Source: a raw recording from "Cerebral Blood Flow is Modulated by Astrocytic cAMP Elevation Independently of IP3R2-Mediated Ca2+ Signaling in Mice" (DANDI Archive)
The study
The authors ask whether a rise in cAMP in mouse cortical astrocytes changes blood vessel diameter, and whether this needs calcium release through the IP3 receptor type 2. Startle sessions are one of the comparisons.

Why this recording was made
It is one of several startle-session recordings from different mice; nobody chose it for what it shows, and it may be uneventful. An awake male mouse, about 17 weeks old, expresses the cAMP sensor Pink Flamindo in astrocytes (Mlc1-driven; brighter when cAMP rises). The cortex, both hemispheres, is seen from above with a one-photon macroscope; vessels are dark and single cells are not resolved. Left: fluorescence, fixed contrast, gamma 0.7. Right: smoothed brightness change from the first 16 s (mid-grey none, white brighter, black dimmer; ±4.1%). Blood volume (less blood can brighten), movement and bleaching also change brightness; bleaching is not corrected, small sideways shifts are. The clip is an excerpt (raw frames 601-1200 of 7440), 4 raw frames averaged per frame, 0.8 s apart, 0 to 119.2 s. Startle times are not stored; one probably falls near 24 s, inferred from jolts in recordings of this series. Scale not recorded; the picture may be rotated or mirrored.

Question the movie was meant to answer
Does the astrocyte cAMP signal change across the cortex around a startle, and if so when, where and in which direction?

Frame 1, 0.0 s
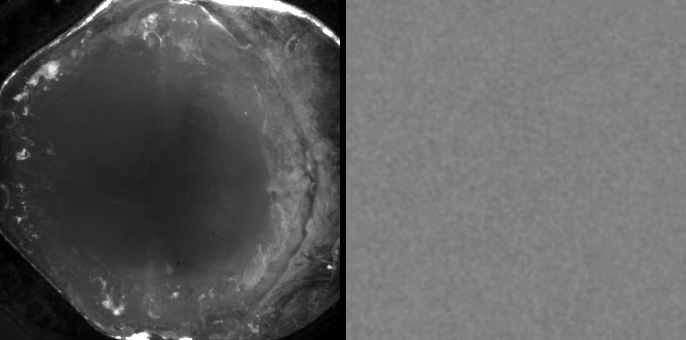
The astrocytes of the dorsal cortex sit between synapses and blood vessels, and their endfeet wrap the vessels. They carry adrenergic receptors. Known from other work: a startle excites the locus coeruleus, whose widely branching axons release noradrenaline across the cortex. Alpha1 receptors then raise astrocyte calcium within seconds, largely through IP3 receptor type 2, while beta receptors raise cAMP, which took 30 to 40 s to peak when noradrenaline axons were driven repeatedly. In the same study, startling air puffs raised astrocyte calcium but no detectable cAMP (PMC6981284), so a single startle may leave Pink Flamindo unchanged. This session asks whether it does, and whether any change is shared by both hemispheres.

For now the mouse is in its pre-startle baseline. The change map is an even mid-grey, partly by construction, because the frame belongs to its own reference period. In the fluorescence, two dim, rounded lobes lie on either side of a faint dark line. They are probably the hemispheres with the superior sagittal sinus between them. The line ends at a darker cross-band, probably the junction with the transverse sinuses, and the tissue beyond it is probably midbrain roof and cerebellum rather than cortex. The bright rim is probably bone, cement and surrounding tissue. Blood absorbs light, so a later brightening could mean more cAMP or less blood, and timing and spatial pattern will have to separate them.

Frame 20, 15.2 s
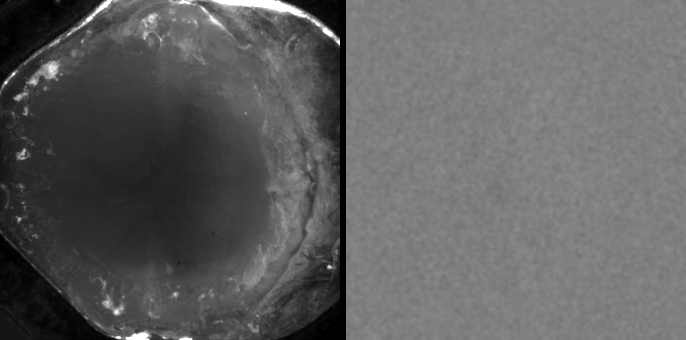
The cortex stays in a quiet baseline, with no sustained shift in astrocyte cAMP over these 15 s, but the large veins are not perfectly still. Around 5 to 6.5 s the probable junction of the sinuses dimmed by about 0.5%, and its arms and the midline line by about 0.2 to 0.3%. Around 11 to 13.6 s the same Y-shaped figure was about 0.2% lighter, and by 15.2 s it was back near or just below baseline. The hemispheres changed by only about 0.1%.

A swing that is strongest along the venous channels and reverses within several seconds fits small changes in their blood content better than a build-up of cAMP. In other awake-mouse work, vessel diameter fluctuates spontaneously near 0.1 Hz and with small body movements, but neither is measured here. The reference is this period's own average, so a slow drift would be partly balanced out. The useful result is a baseline for comparison: a startle response should be larger or last longer than these swings, and an astrocyte response should not be confined to the veins.

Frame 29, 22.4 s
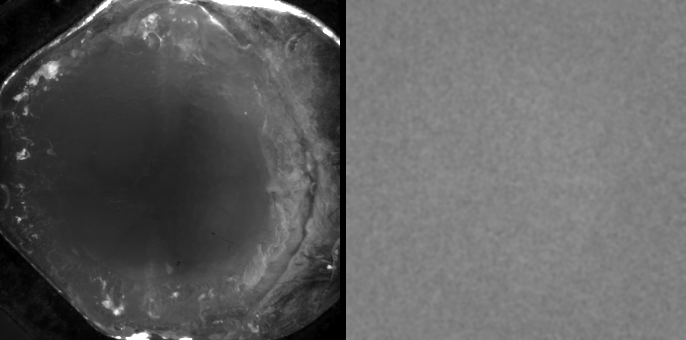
The cortex is still at rest, and its astrocytes show no sustained change in cAMP just before the probable startle. The venous junction flickers again: it was about 0.4% darker at 16.8 s and about 0.6% lighter at 18.4 s, then returned to baseline within a second. Around 19 s both hemispheres and the tissue beyond the junction dipped together by about 0.1 to 0.25%, and by 22.4 s they were back at baseline or 0.1 to 0.2% above it.

A patch that changes sign within about 2 s is unlikely to be cAMP building up and being cleared in astrocytes. A brief change in blood content at the junction of the large veins, or slight brain movement, is more plausible, though neither can be identified here. The shared small dip fits a global fluctuation in blood volume. Any response to the startle would therefore start from a nearly flat baseline.

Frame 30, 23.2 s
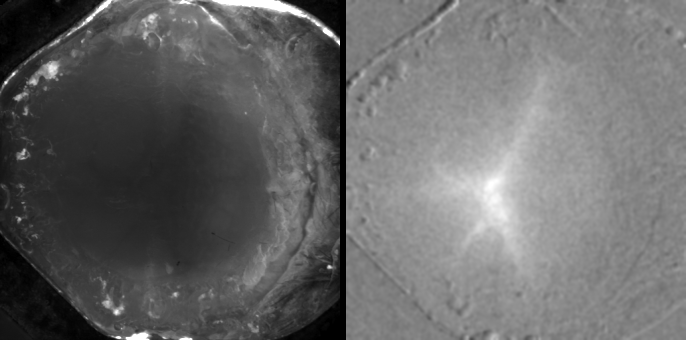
The startle has probably just reached the mouse, and the first thing to react looks like the blood in the great venous sinuses rather than astrocyte cAMP. Within one 0.8 s step a Y-shaped figure brightens, to about +3.5% at its junction and about 2% along its three arms. The stem runs between the two hemispheres, as the superior sagittal sinus does, and the other two arms spread to either side like the transverse sinuses. Short tributaries join near the junction. The hemispheres themselves lighten by only about 0.7%.

The head or brain also moved slightly: faint paired light and dark edges now outline the bone and window rim. In other work, large draining and meningeal veins lose blood early when a mouse starts to run (PMC11931294), and most dural vessels narrow (PMC4181491). Veins holding less blood would absorb less light. Sudden muscle contraction raising intracranial pressure is my guess at the cause here; tissue displacement or a focus change could add to it. A receptor-driven cAMP rise should be slower and less vessel-shaped, so the coming seconds matter more for the astrocytes.

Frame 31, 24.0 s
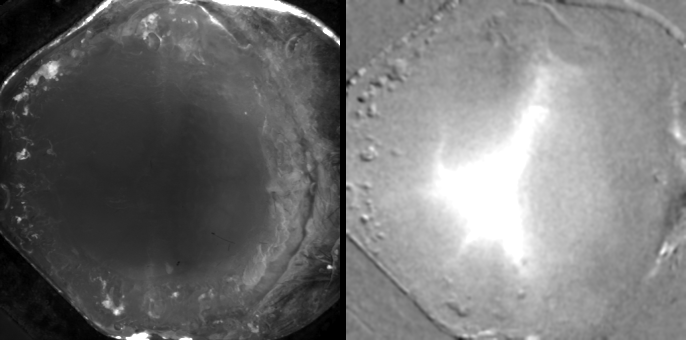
The startle response is still growing, and it now looks more like a mechanical or blood-volume change than astrocyte signalling. In 0.8 s the arms have thickened and merged into a patch that exceeds the +4.1% limit, so its true peak is hidden. The patch fills the angle between the sinuses, on both sides of the midline, over the parts of both hemispheres nearest the junction. It therefore reaches beyond the veins themselves.

A good guess is that straining or a jolt raises pressure in the head and presses the brain toward the overlying bone or window, squeezing blood from the sinuses, surface veins and the capillary bed around them. Stronger paired edges along the rim show that movement continues, so displacement or focus may add to the brightening.

The rest of the brain brightens as well: by about 1.4 to 2% over much of both hemispheres and by about 2% in the tissue beyond the transverse sinuses. A rise this broad could look like noradrenaline reaching astrocytes everywhere, but it arrived within about 1.6 s and together with the movement. Less blood, scattered light or displacement explains that speed better than cAMP.

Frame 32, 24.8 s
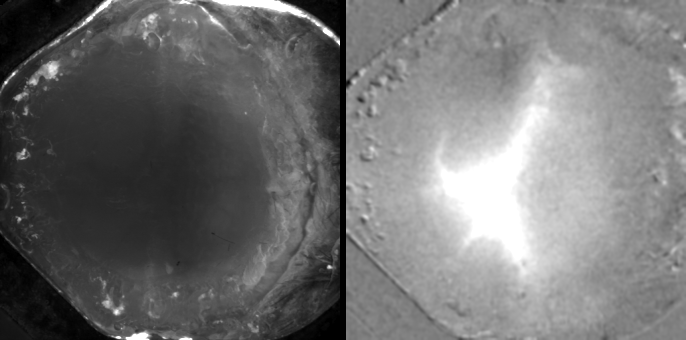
The fast phase of the startle response has stopped growing and the brain is starting to recover, probably as blood returns to compressed vessels. The patch around the venous junction still exceeds the upper limit, so its true peak remains hidden, but its outer boundary has drawn in and its area above the limit is about a fifth smaller. The arms have narrowed slightly and the short tributaries remain traceable.

Paired edges persist around the rim and are only a little weaker, so the head or brain has not yet returned to its starting position. Part of the brightening could still come from that displacement.

In both hemispheres the lightening away from the patch has eased to about 1.4 to 1.5%, and beside the upper transverse sinus a small area is already marginally below baseline. The tissue beyond the sinuses still holds at about 2%. A brightening that starts to reverse within a second is not what cAMP accumulating in astrocytes would do, so there is still no separable cAMP rise.

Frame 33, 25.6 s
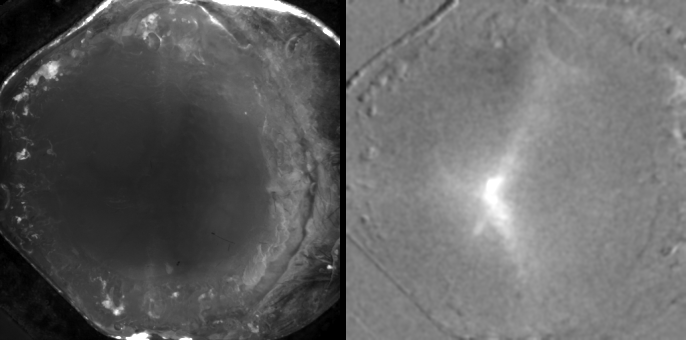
Blood is probably rushing back into the squeezed vessels, so the fast startle response is collapsing. Within 0.8 s most of the patch has fallen back below the upper limit, leaving a small saturated core at the venous junction, a faint upper arm and short tributaries. The cortex between the sinuses recovered before that junction, which also brightened strongly at the start, as expected if compression was greatest there. The Y shape is clear again, though displacement or focus could still contribute.

The rim's paired edges have weakened too, so the brain is probably settling as pressure falls.

In other work, astrocyte cAMP driven by noradrenaline takes tens of seconds to peak and longer to clear (PMC6981284), so this drop is too fast for that to be likely. The broad lightening of both hemispheres has vanished in the same step, and their outer parts have fallen slightly below baseline. That early rise was therefore probably not cAMP. Any adrenergic response has yet to appear.

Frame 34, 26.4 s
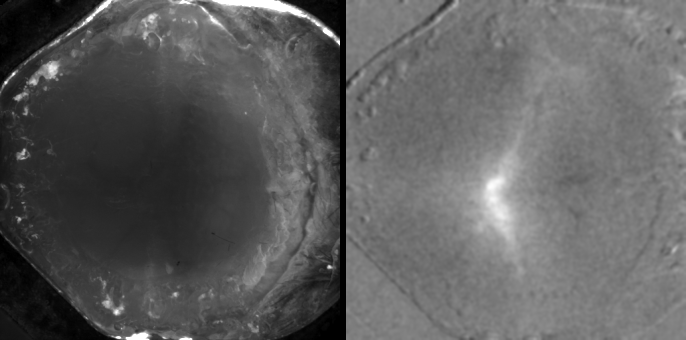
The brain is moving from the squeezed state into what is probably a filling phase, with blood volume rising above baseline. The bright core at the venous junction has mostly dropped below the upper limit, the upper transverse sinus has thinned to a narrow line and the tributaries have nearly gone. A bent strip through the junction remains, consistent with the large sinuses recovering last, though residual displacement could also hold it there.

The main change is general: both hemispheres are now about 0.4 to 0.8% below baseline, two or more times the swings seen before the startle, and the tissue beyond the sinuses is about 0.2 to 0.5% below. There, thin darker streaks have appeared near the midline. Their shape suggests surface vessels widening or refilling. In other awake-mouse work, pial arteries dilate rapidly and veins more slowly during running, while dural vessels narrow (PMC4181491), so tissue gaining blood while the sinuses stay depleted is plausible.

A fall in astrocyte cAMP could also darken the map, but would not readily draw thin streaks. More blood could now hide a small cAMP rise.

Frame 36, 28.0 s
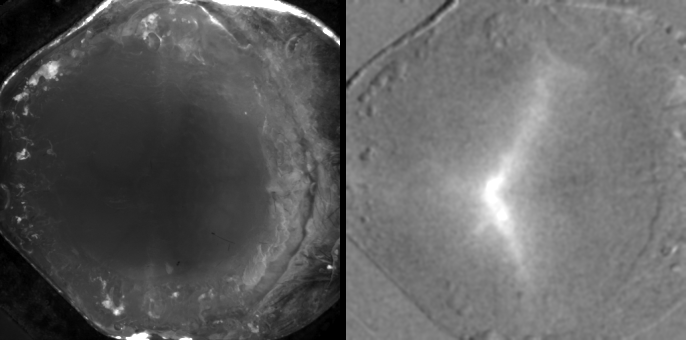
The venous sinuses are losing blood again, in a second, gentler phase, so the recovery of the channel has reversed. The junction changes little up to 27.2 s, when the upper transverse sinus becomes broader and more diffuse. By 28.0 s both transverse arms are brighter and longer, the junction reaches the upper limit again, and the upper arm's far end forks.

This time the hemispheres beside the junction lighten much less than at 24 s, and the rim's paired edges do not strengthen, so a new jolt seems less likely than reduced blood in the sinuses themselves, though focus remains possible. In other awake-mouse work most dural vessels narrow during running (PMC4181491); something similar could be happening here, but behaviour is not shown.

Meanwhile the broad dimming is easing. At 27.2 s both hemispheres were still about 0.3 to 0.6% below baseline and the dark streaks beyond the sinuses remained. By 28.0 s the deficit is about 0.1 to 0.4% and the streaks have mostly faded, as expected if a brief rise in tissue blood volume is ending. There is no broad astrocyte cAMP rise about 5 s after the jolt.

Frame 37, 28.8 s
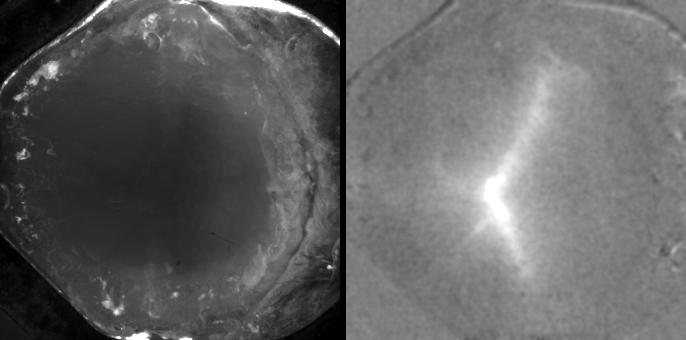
The venous sinuses are probably still losing blood, so the second phase is deepening, most of all at their junction. There the two spots above the upper limit have joined into one longer core, a short tributary stands out more clearly, and both transverse arms have brightened. The emptying remains uneven along the channel.

The rim's paired edges have weakened further while the channel brightened. That makes sideways movement a poor explanation and favours a real change in vessel filling, although a shift in depth or focus would not necessarily show at the rim. The same Y led the first response, as expected if the sinus junction is where blood is most easily displaced.

The tissue beyond the transverse sinuses has begun to lighten, by about 0.4 to 0.6% over much of its extent, while the hemispheres away from the channel have only returned to baseline and their outer parts remain slightly below it. An astrocyte cAMP rise across both hemispheres is still not evident.

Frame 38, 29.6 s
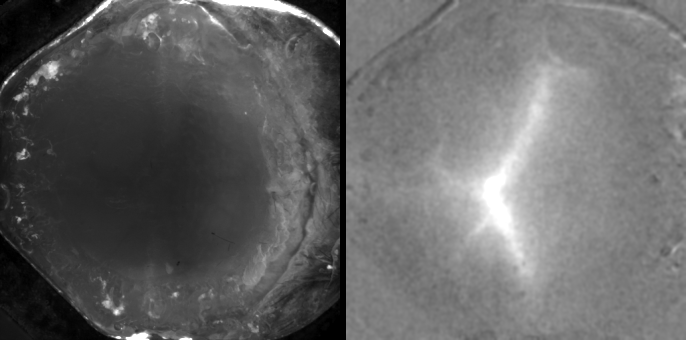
The loss of blood is probably spreading from the large sinuses into smaller veins that join them. The core above the upper limit has widened around the junction, both transverse arms have brightened, and thin tributaries now stand out near the junction, along with the stem between the hemispheres. The fork at the upper arm's far end is sharper too. The rim's paired edges have barely changed, so sideways movement still explains little.

The tissue beyond the transverse sinuses keeps lightening, to about 0.4 to 1%, whereas the hemispheres away from the veins are only about 0.2% above baseline. This could be less blood in small vessels, scattered light or the start of an adrenergic cAMP rise about 6 s after the jolt; it needs to persist and outlast the vessel pattern. Vessel shape alone does not exclude astrocytes, because their endfeet follow vessels within the brain, but a dural sinus is not wrapped by them, and this figure first appeared within 0.8 s, which favours blood or mechanics.

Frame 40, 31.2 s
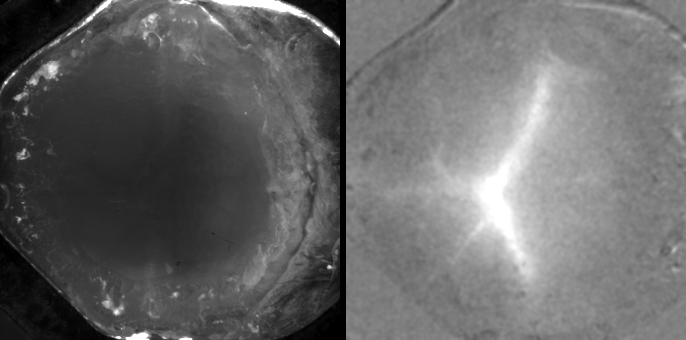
The sinuses and their tributaries are probably emptying further, and the tissue beyond the transverse sinuses is lightening steadily. Between 29.6 and 31.2 s the core above the upper limit thickens around the junction and runs down the lower arm. The thin stem between the hemispheres lengthens outward, and a curved tributary on one hemisphere is traceable farther toward the edge. The rim's edges stay nearly unchanged.

This second phase has built steadily for about 4 s, whereas the first peaked within about 2 s, so calling it a "squeeze" may be wrong. In other work, noradrenaline contracts arterial muscle and can contract capillary pericytes, while locus coeruleus activation has both lowered and raised blood flow (PMC12516802), so active narrowing or reduced inflow is an alternative to pressure.

The lightening beyond the sinuses now reaches about 1 to 1.3%, against about 0.3 to 0.5% in the nearer parts of both hemispheres. It also fits the start of a slow astrocyte cAMP rise, about 8 s after the jolt. It grew in step with the emptying channel and is strongest near it, so less blood or scattered light remains at least as plausible.

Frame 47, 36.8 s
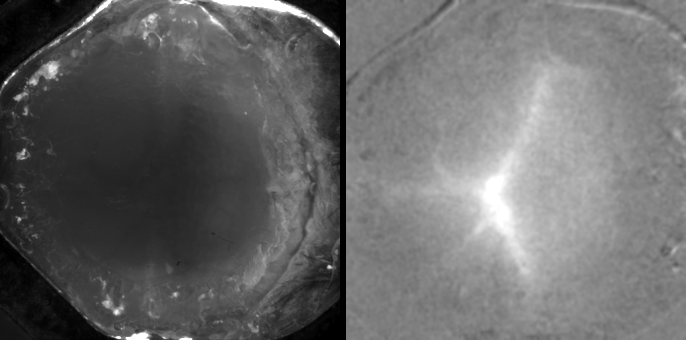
The venous sinuses are now refilling, while part of the tissue beyond them keeps lightening, so the two signals are starting to separate. The channel's brightening peaks at about 32 to 33.6 s. The saturated core then shrinks back toward the junction, and the upper transverse arm and the tributaries fade by 36.8 s.

Beyond the sinuses the light area becomes broader and smoother. Its inner part peaks with the channel, near 1.5% at 33.6 s, but its outer part is still rising at 36.8 s, at about 1.2 to 1.4%. That weakens my earlier suggestion of light scattered from the channel. About 13 s after the jolt, this slow build-up and diffuse shape fit adrenergic cAMP accumulating in astrocytes. Noradrenaline can also constrict vessels in other work, however, and less capillary blood would look much the same. A faint light line near the midline of this tissue at 32 to 35.2 s hints that small surface vessels there held less blood too.

Both hemispheres have lightened as well, but only by about 0.4 to 0.5%, and nearly equally. If the response outlasts the channel's recovery, cAMP becomes more plausible.

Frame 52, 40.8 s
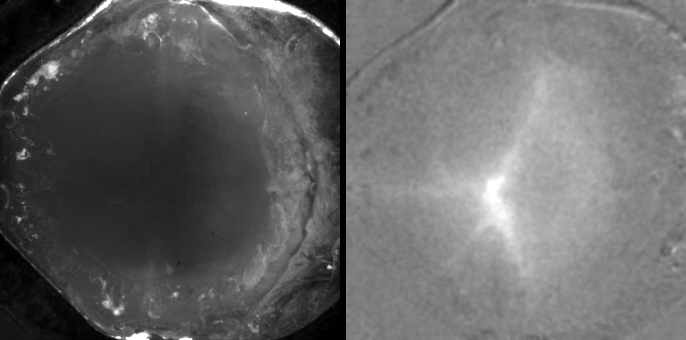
The venous sinuses keep refilling slowly, while the lightened tissue beyond them has stopped building and mostly holds. The saturated core shrinks toward the junction, the lower arm falls below the upper limit, and the upper arm fades until, by 40.8 s, it is only a little brighter than that tissue. The tributaries briefly sharpen at 37.6 s, then fade. The rim barely changes, so sideways movement explains little.

The outer part of the diffuse area peaks near 39 s at about 1.2 to 1.4%, and the inner part has eased from about 1.4 to 1.2%. A plateau about 17 s after the jolt could mean astrocyte cAMP being made and cleared at similar rates, though it is early compared with the 30 to 40 s to peak measured during repeated noradrenaline release (PMC6981284). Slow recovery of capillary blood would fit too, and the channel has not recovered enough to separate them.

The response divides at the transverse sinuses rather than at the midline: the two hemispheres match each other at about 0.4%, while the tissue beyond the sinuses is about three times lighter. A difference between brain regions, in sensor level, astrocytes or blood volume, is more likely than one hemisphere responding more.

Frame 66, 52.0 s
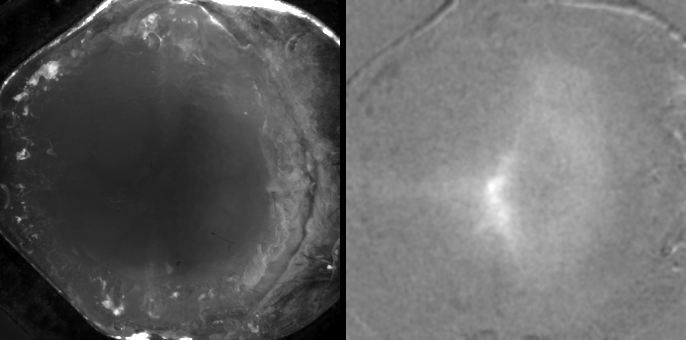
The venous sinuses are still refilling, while the tissue beyond them fades more slowly, so the diffuse signal now outlasts part of the vessel signal. The upper transverse arm has fallen from about 3.3% to 1.2% and no longer stands out from the tissue behind it. The junction and the lower arm dim more slowly, with short tributaries still visible.

That persistence, nearly 30 s after the jolt, makes slowly cleared astrocyte cAMP more plausible, and bleaching would push the other way. The lightening is no longer even, however: from about 43 s a less bright centre beside the junction, now about 0.85%, is bordered by a lighter arc of about 1 to 1.3% that extends to the outer margin. Astrocytes may differ in cAMP between these zones, or more blood in the centre may mask it.

The junction's slow decline fits poorly with the brief pressure squeeze I first proposed; lasting vessel narrowing or a small change in brain depth fits better. Both hemispheres have fallen to about 0.2% above baseline, close to the pre-startle wobble, so a lasting cortical response is unsupported.

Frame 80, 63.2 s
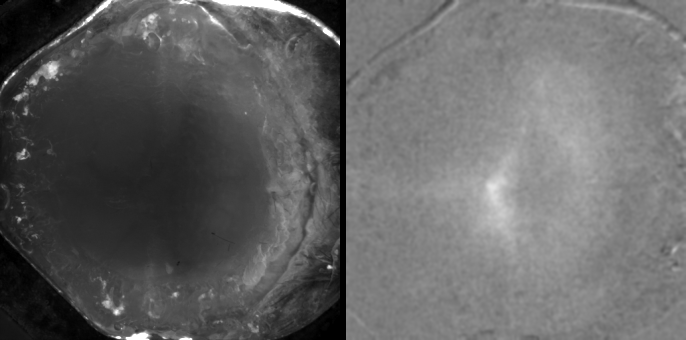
The brain is slowly heading back toward baseline, with the venous sinuses and the diffuse area beyond them now declining together. The junction has dimmed to about 2.8% but is still the brightest feature about 40 s after the jolt. The arms and tributaries sharpen briefly around 56 to 57.6 s, then blur and fade, probably a small fluctuation in vessel filling during recovery.

Beyond the transverse sinuses, the less bright centre has drifted down to about 0.6%, while the surrounding arc is weaker but still traceable, most clearly in its upper part at about 1.1%. This slow fading fits astrocyte cAMP being broken down, but returning capillary blood would look the same, and bleaching could add to it.

The earlier point that the diffuse signal outlasts the vessel signal holds only for the arms: the junction has outlasted much of the diffuse area, so persistence alone is weak evidence for cAMP. Both hemispheres stay within about 0.2% of baseline apart from the faint band of the sagittal sinus between them, so the lasting response remains concentrated beyond the transverse sinuses.

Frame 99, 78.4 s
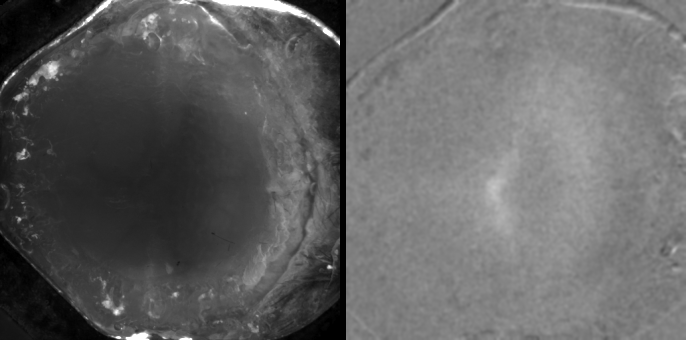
The brain continues its slow recovery, about 55 s after the jolt, and the venous junction is now losing its signal faster than the diffuse arc beyond the sinuses. The junction holds near 2.4% until about 74 s, then falls to about 1.9% by 78.4 s. The lower arm has lost nearly half its remaining signal since 63.2 s, and the tributaries and the band of the sagittal sinus largely fade. The upper arm sharpens and blurs again on the way, which looks like small changes in vessel filling rather than a new response.

The arc loses only about 10 to 25% over these 15 s, so the two signals no longer decline together. A signal that lingers while the sinuses refill fits slow clearance of astrocyte cAMP, but capillary blood could recover on its own schedule. The centre between junction and arc is only about 0.4% above baseline, and both hemispheres are close to baseline. Noradrenaline axons reach the whole cortex (PMC4140213), so a signal that lingers mainly outside it is not what a widespread cortical response predicts.

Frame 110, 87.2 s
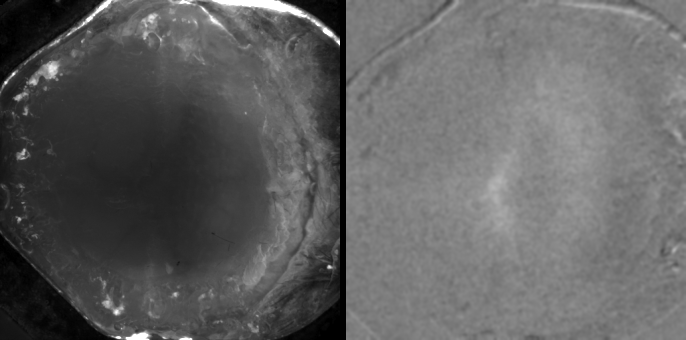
The recovery continues over these 9 s at about the same slow pace, about 64 s after the jolt. The venous junction falls from about 1.9 to 1.3%, and both transverse arms fall by roughly a third. A small, brief rise near 84.8 s interrupts the decline without reversing it. The arc beyond the sinuses weakens as well, to about 0.8% in its upper part and 0.2 to 0.3% elsewhere, and the tissue between it and the junction is now within the size of the pre-startle swings.

A channel still brighter than baseline after a minute suggests that the sinuses have not fully refilled, or that the brain settled at a slightly different depth; the rim shows no new jolt, but would not necessarily reveal a depth change. The arc now fades proportionally as much as the channel, so it no longer behaves like a separate, slower signal. Its decline is compatible with clearance of astrocyte cAMP, with blood volume recovering in both places, or with bleaching. Both hemispheres are back at baseline.

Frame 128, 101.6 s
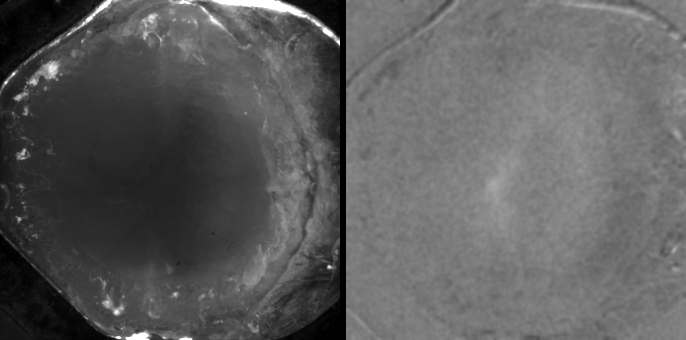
The recovery pauses and then steps down, about 78 s after the jolt, with no new brightening response. The venous junction hovers at about 1.2 to 1.6% from 88 to 100 s, its arms sharpening a little around 94 to 99 s as they have before, and drops to about 1% at 101.6 s. The step is shared: between 99.2 and 101.6 s the hemispheres, the sinuses and the tissue beyond all lose about 0.2 to 0.45%, leaving the hemispheres about 0.2% below baseline. A fall this quick and general fits a rise in blood volume or a mechanical change better than astrocytes breaking down cAMP, although the rim shows no jolt. The arc beyond the sinuses has weakened too and its distinct shape is being lost.

At the outer margin, most clearly on its lower side, the map has become darker than mid-grey. This band lies over the bright rim of the preparation rather than the dim brain surface, and it has darkened slowly over many seconds, so bleaching or a change at the window edge is more likely than a fall in cortical cAMP. The same bleaching may contribute to the arc's fading. No sustained cAMP rise remains in the hemispheres.

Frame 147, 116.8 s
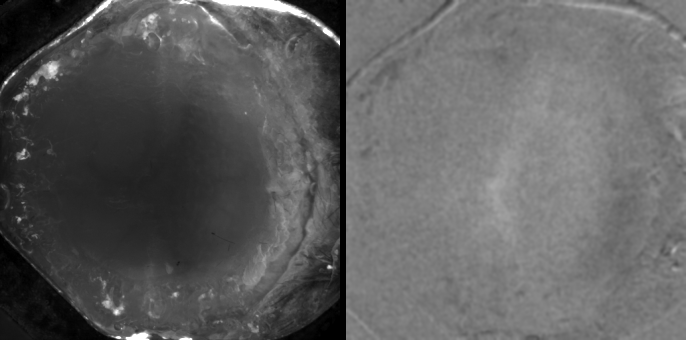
The venous sinuses almost returned to their baseline filling about 85 s after the jolt, then partly emptied again, so they are fluctuating rather than simply recovering. The junction fades to about 0.4% at 108.8 s, and both transverse arms reach baseline by about 111 to 112 s. The junction is brighter again from 110 s, and by 116.8 s both arms are traceable at about 0.5%, far weaker than in the startle response. This makes a fixed shift in brain depth, which I offered earlier, a poorer explanation; changing vessel filling or small reversible movements fit better, and no rim jolt accompanies the return.

The tissue beyond the sinuses kept a faint lightness in its upper part while the junction was faintest. Yet it dipped at 110 to 112 s and rose again by 116.8 s along with the transverse arms and, more weakly, both hemispheres. Changes shared by sinuses and tissue point to blood volume for this late fluctuation and leave little that needs astrocyte cAMP. The two hemispheres match each other, slightly below baseline, so brightness gives no late sign of cortical cAMP.

